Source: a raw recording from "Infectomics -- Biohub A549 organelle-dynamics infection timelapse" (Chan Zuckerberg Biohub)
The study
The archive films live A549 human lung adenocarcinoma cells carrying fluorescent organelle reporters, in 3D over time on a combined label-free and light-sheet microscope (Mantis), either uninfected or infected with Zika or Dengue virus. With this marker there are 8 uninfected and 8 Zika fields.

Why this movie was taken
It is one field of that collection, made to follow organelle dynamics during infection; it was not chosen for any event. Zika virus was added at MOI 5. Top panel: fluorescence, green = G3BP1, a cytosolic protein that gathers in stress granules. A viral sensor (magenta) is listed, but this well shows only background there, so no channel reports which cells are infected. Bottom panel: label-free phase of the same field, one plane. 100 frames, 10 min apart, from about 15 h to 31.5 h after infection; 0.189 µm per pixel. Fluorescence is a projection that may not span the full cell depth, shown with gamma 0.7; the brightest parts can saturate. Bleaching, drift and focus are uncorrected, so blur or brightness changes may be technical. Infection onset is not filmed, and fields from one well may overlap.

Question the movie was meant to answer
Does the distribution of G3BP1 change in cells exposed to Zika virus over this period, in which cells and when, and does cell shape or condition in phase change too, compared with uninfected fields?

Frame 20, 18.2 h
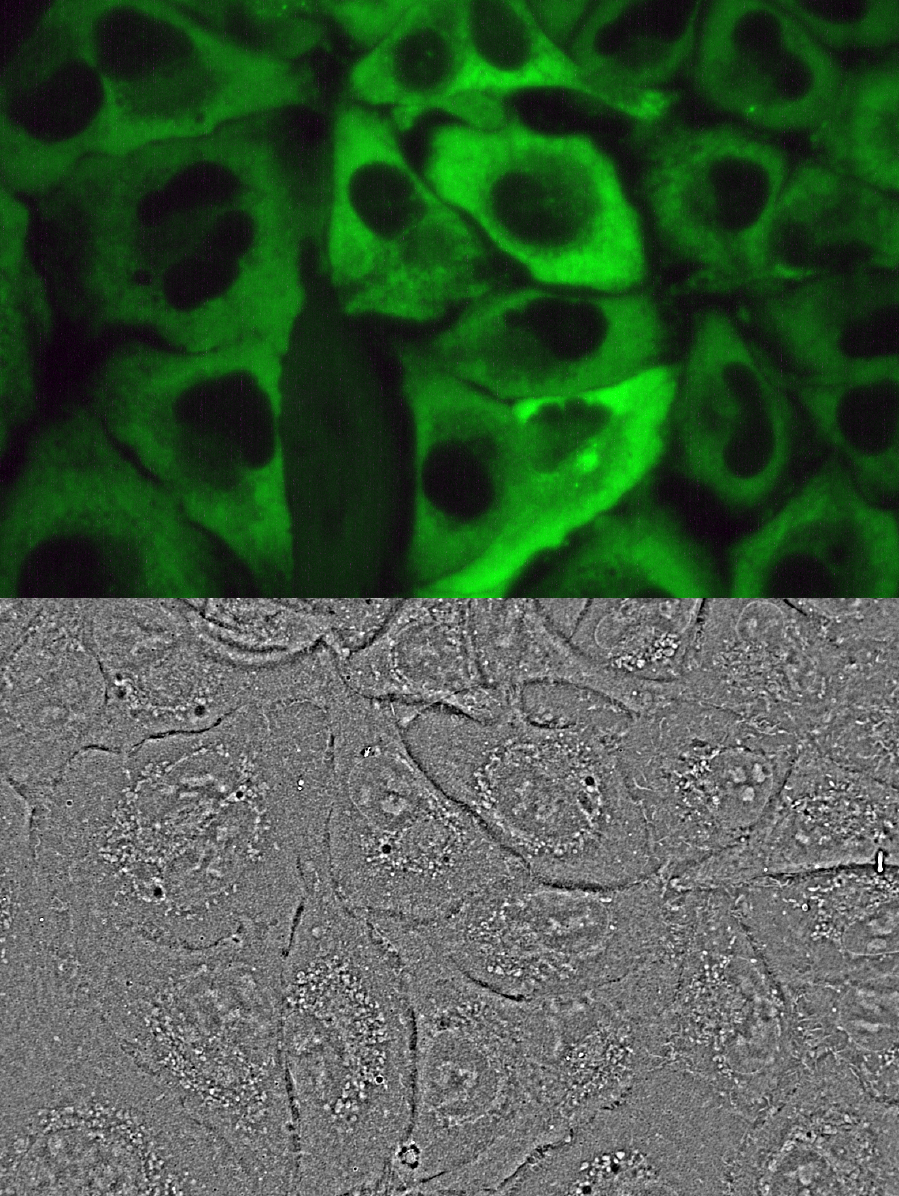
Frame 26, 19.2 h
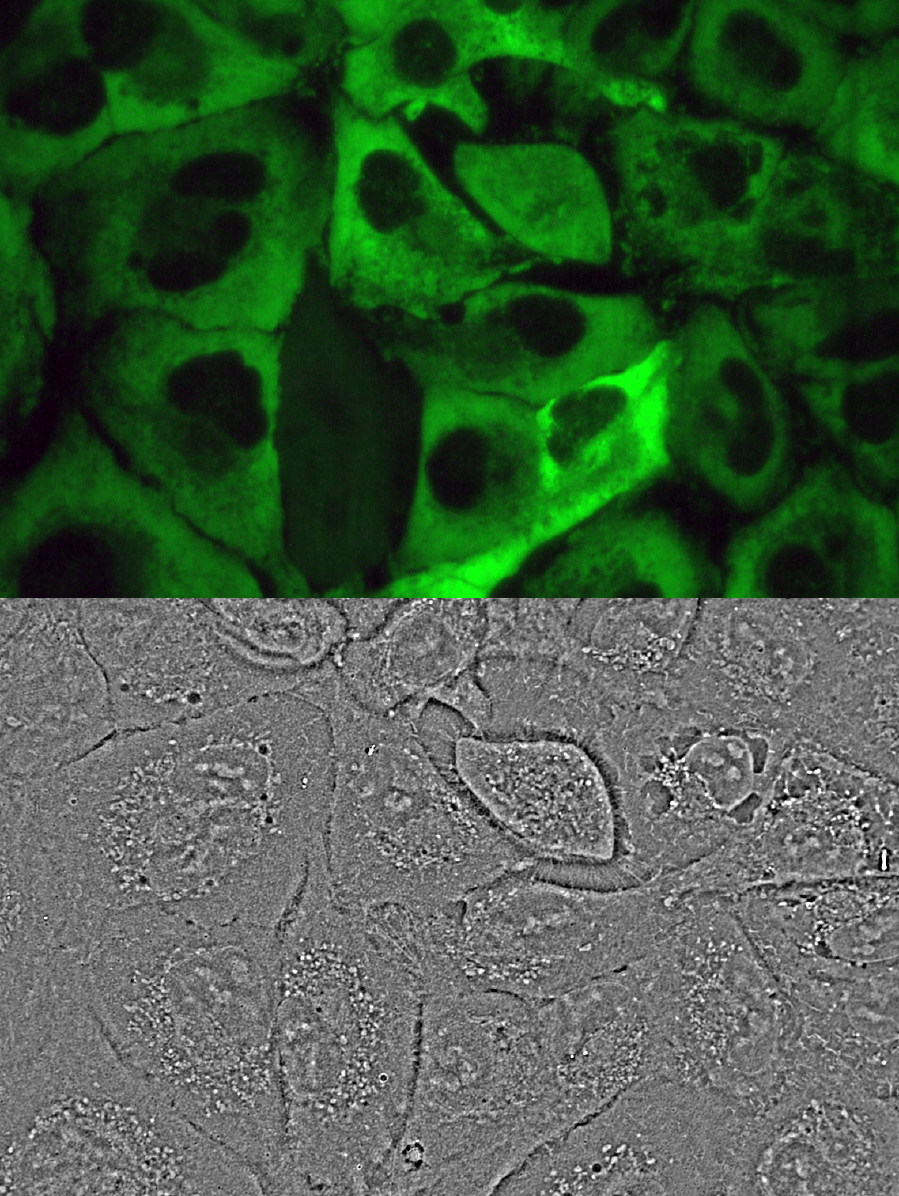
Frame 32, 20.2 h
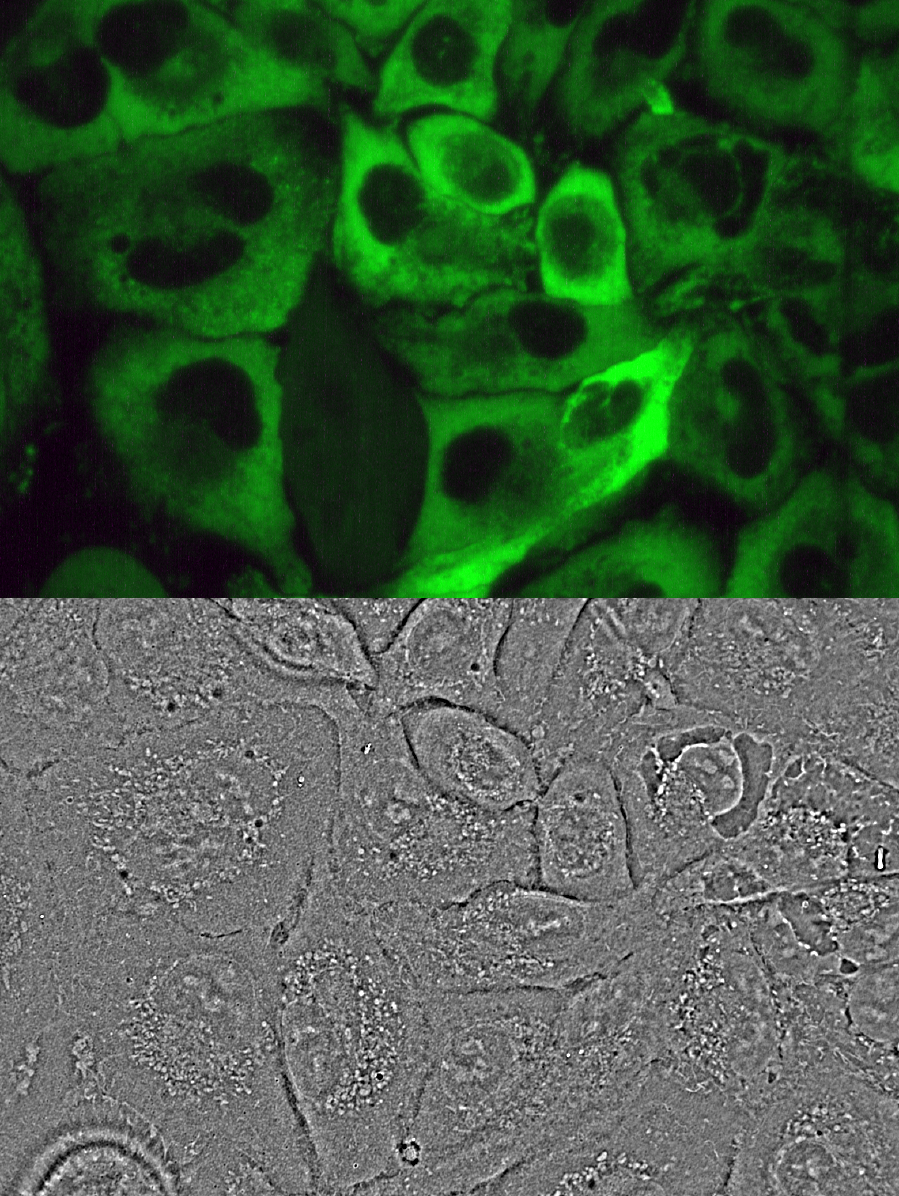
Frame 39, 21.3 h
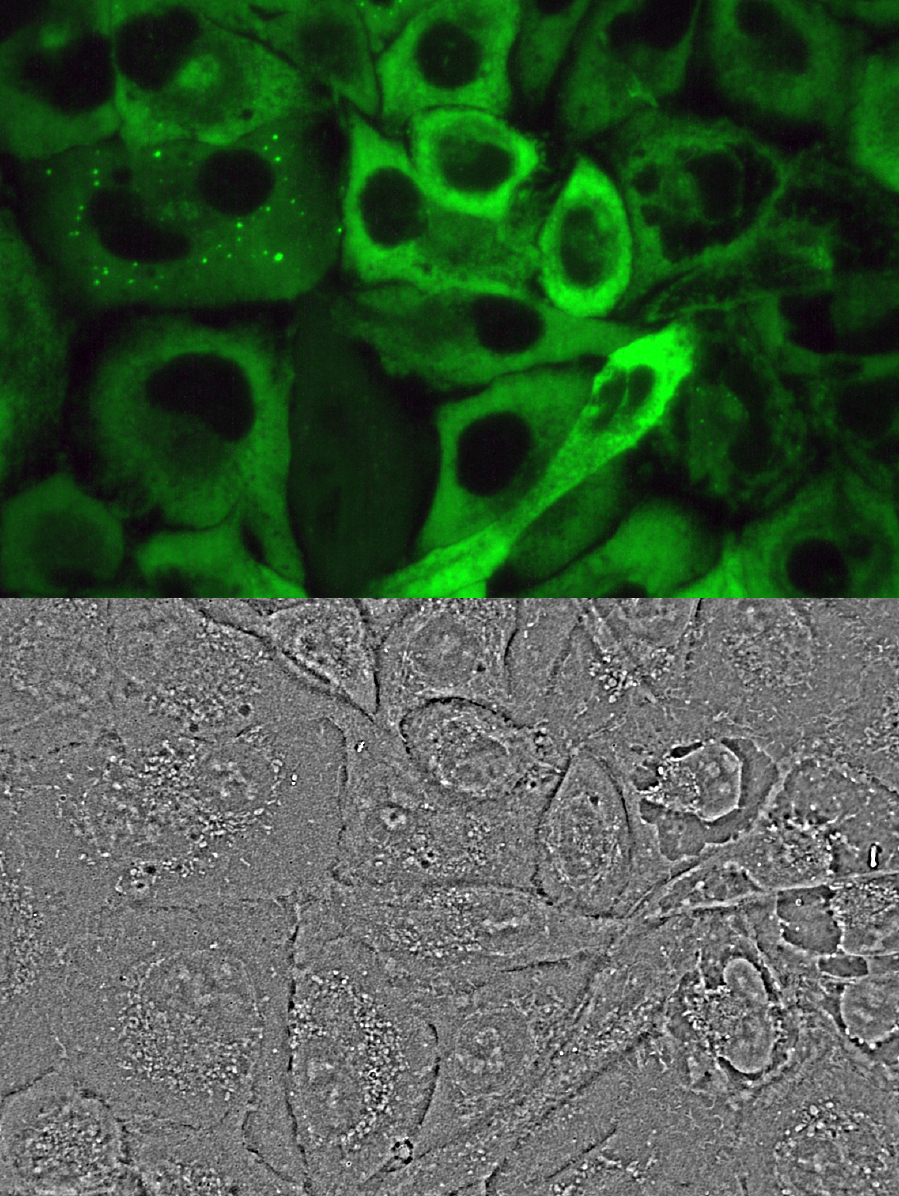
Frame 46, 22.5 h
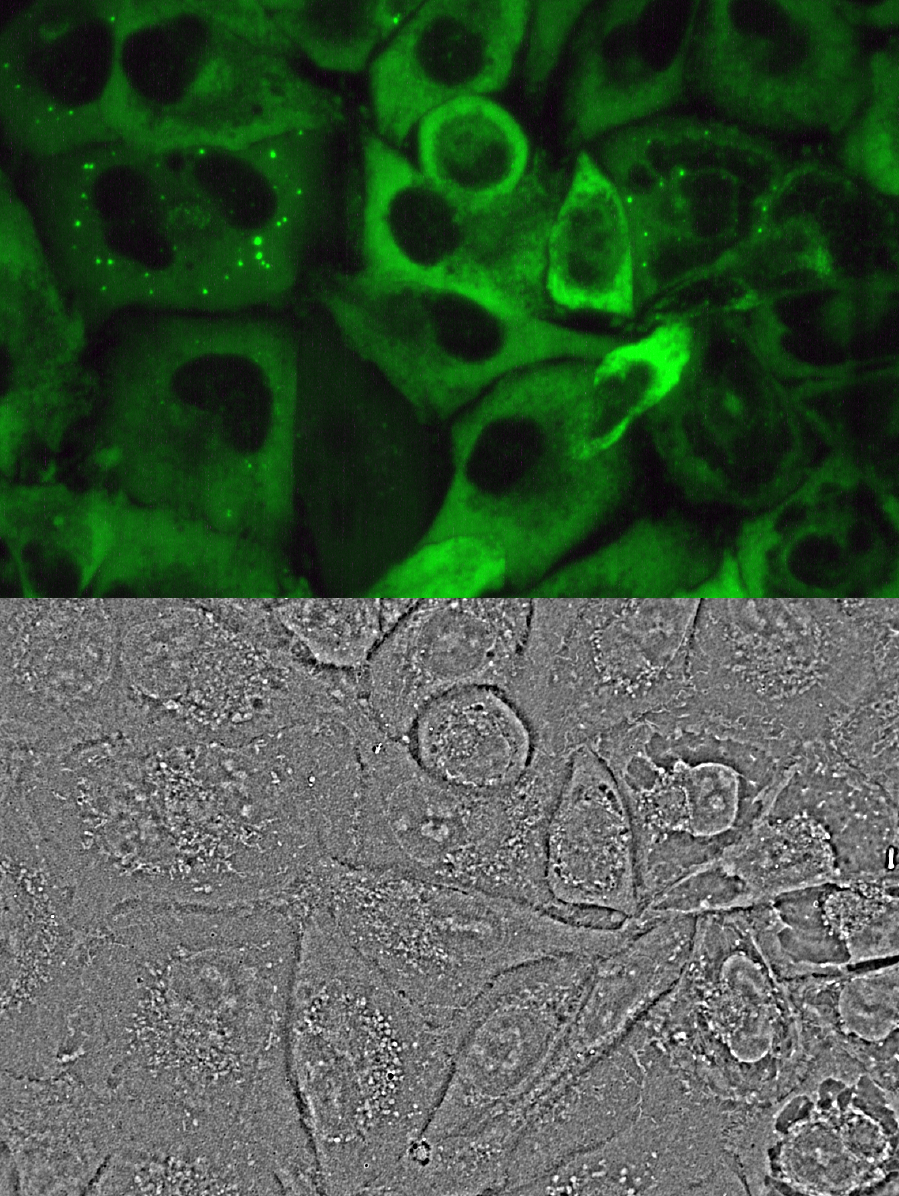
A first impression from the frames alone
Diffuse G3BP1 falls sharply as cells vacuolate, before or together with granule formation. Seen: the first vacuolating cell is moderately bright at 18.2 h, dim and mottled by 19.2 h, and gains clear puncta only near 21.8 h. The bright daughters drop to near their dim neighbours' level between about 22.5 and 23.5 h, as mottling and then small puncta appear. Nearby bright cells do not fade in step, so whole-field bleaching is an unlikely cause. Inference: the puncta look too small to hold the missing protein. Loss of soluble protein by membrane leakage, cleavage or reporter turnover, or dilution by swelling and flattening, could explain it. A drop in diffuse G3BP1 might be an earlier marker of commitment than granules. Projection and focus limit brightness comparisons.

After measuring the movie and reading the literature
Stress-granule protein dims around vacuoles and granules
In Zika-exposed lung cells that fill with vacuoles, a stress-granule protein does dim, sometimes before granules appear and more consistently as they appear, but these thin images cannot show whether protein is lost or only excluded, spread out or evened out.

The tests that would settle this, a z-sum per cell, an inert cytosolic marker, a leak dye and a blot, cannot be run on this file, and I did not run a focus test. What follows is timing, not cause.

The first reader saw diffuse G3BP1 fall as cells vacuolate, before or with granules. The fading is real, but the cited example is weak. In the first vacuolating cell, G3BP1-free holes open around the nucleus and pull the average down about 15% by 19.2 h, while cytosol between them stays about as bright (p90 0.28 before, 0.25-0.33 during). It then fades 28% from its peak before granules, and a further 19% when puncta appear at 21.8 h. The bright daughters lose 40-50%, partly while re-spreading before any vacuole.

Counting cells: at vacuole onset 4 of 9 dim by at least 10% (median -4%). Including later vacuolated periods, 6 of 9 do so before or without measured granule onset, which supports the reader's 'before or together'. At granule onset 10 of 10 dim (median about -20%), 9 beyond a reference, including one cell without vacuoles. So granule onset is the more consistent time, but not the only one. In another well two cells dimmed while vacuolating (0.41 to 0.23; 0.32 to 0.23), then held steady while fully vacuolated, and dimmed again by 25-27% with puncta. Steady vacuolation therefore need not be accompanied by continued dimming.

Whether protein is lost is undecided. At granule onset 5 of 8 cells show dim zones rising as bright zones fall, and 3 of 8 keep footprint totals within 3%. But 5 of 8 lose 7-18%, and three show no dim-zone rise; one cell's evenness change is no larger than in controls. Visible puncta hold only 3-7% of signal in three measured cells.

The projection could contribute: it is shallow, flat neighbours vanish when focus shifts (f57), and blur or flattening alone can dim bright zones and raise dim ones. A steady neighbour and cell-specific timing argue against a field-wide effect, not against local flattening. Footprints were drawn by hand, windows chosen after viewing, and control 5-frame changes reach -29% in well-tracked regions, so no single step is decisive.

No channel identifies infected cells here; two uninfected fields showed no vacuolated or granule-forming cells in sampled frames. Zika vacuolisation, small round G3BP1 bodies in A549 and a modest G3BP1 decrease in infected Huh7 are in print. What remains new is the live timing in 11 cells from two wells. Evening-out by release from mRNA, and use as a marker of commitment to death, are untested.

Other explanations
Real loss of G3BP1 (cleavage, turnover, reduced synthesis), at least in part: about 25%. For: 5 of 8 cells lose 7-18% of footprint total at granule onset; early falls in lens, mid, D2, A, Q; a modest G3BP1 decrease on blot in Zika-infected Huh7 cells. Against: A, B, U totals within 3%.
Thin projection, focus or flattening as main cause: about 20%, higher for the daughters. For: projection is shallow (f57 neighbours go black); blur would itself raise dim zones and lower bright ones, as in the levelling; daughters spread. Against: dimming falls at different frames in different cells and neighbour N is steady; but no sharpness test was run, so it stays open.
Bleaching as main cause: about 2%; field median 0.118 -> 0.10 from f35 to f44, cells dim at different frames.
Plasma-membrane leak: about 3%; signal and shape persist for hours, but no dye tests it.
Sequestration in granules alone: not enough in this projection, where spots hold 3-7% of signal.

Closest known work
Nearest, PMC7008361 (opened, passages): small round G3BP1-positive RNase L-dependent bodies in A549 and live imaging of granules after dsRNA; same puncta look; differs: dsRNA transfection, no vacuoles, no diffuse-pool time course in the passages read.
PMC6613768 (opened, passages): Zika in Huh7; modest G3BP1 decrease on blot, no cleavage product detected, G3BP1 redistributed in fixed cells; differs: not live, no vacuolated cells in the passages read.
PMC10830107 (opened, passages): about 10% of ZIKV-infected A549 contain SGs at 24 h; differs: no diffuse-pool time course in the passages read.
PMC7508361 (opened, passages): Zika vacuolisation and paraptosis-like death in myoblasts; cites Monel et al. 2017 (PMC5470047, not opened); no G3BP1 in the passages read.
Left as new: only the live timing of diffuse G3BP1 against vacuoles and granules in 11 measured cells.

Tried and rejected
My first version said the fall mostly accompanies granules rather than preceding them, and that the total changes little. Withdrawn: 6 of 9 vacuolating cells dim at least 10% before or without measured granule onset, and only 3 of 8 keep their total within 3%. Whole-footprint mean rejected as a measure of loss because vacuole holes drive it. p90 in an ellipse misreads thin rims and may exaggerate pre-granule falls (D1, D2, lens). Fixed ellipses can include gaps or neighbours, which affects p10. Reference F was lost by its ROI. Fixed-threshold spot counts also catch texture in bright cells (D1, D2, P), so onset there was judged by eye. Windows chosen after viewing; no blinding, automated segmentation, sharpness test or raw z-stack. field_C_2_000000 not measured (brightness jumps, black frames).

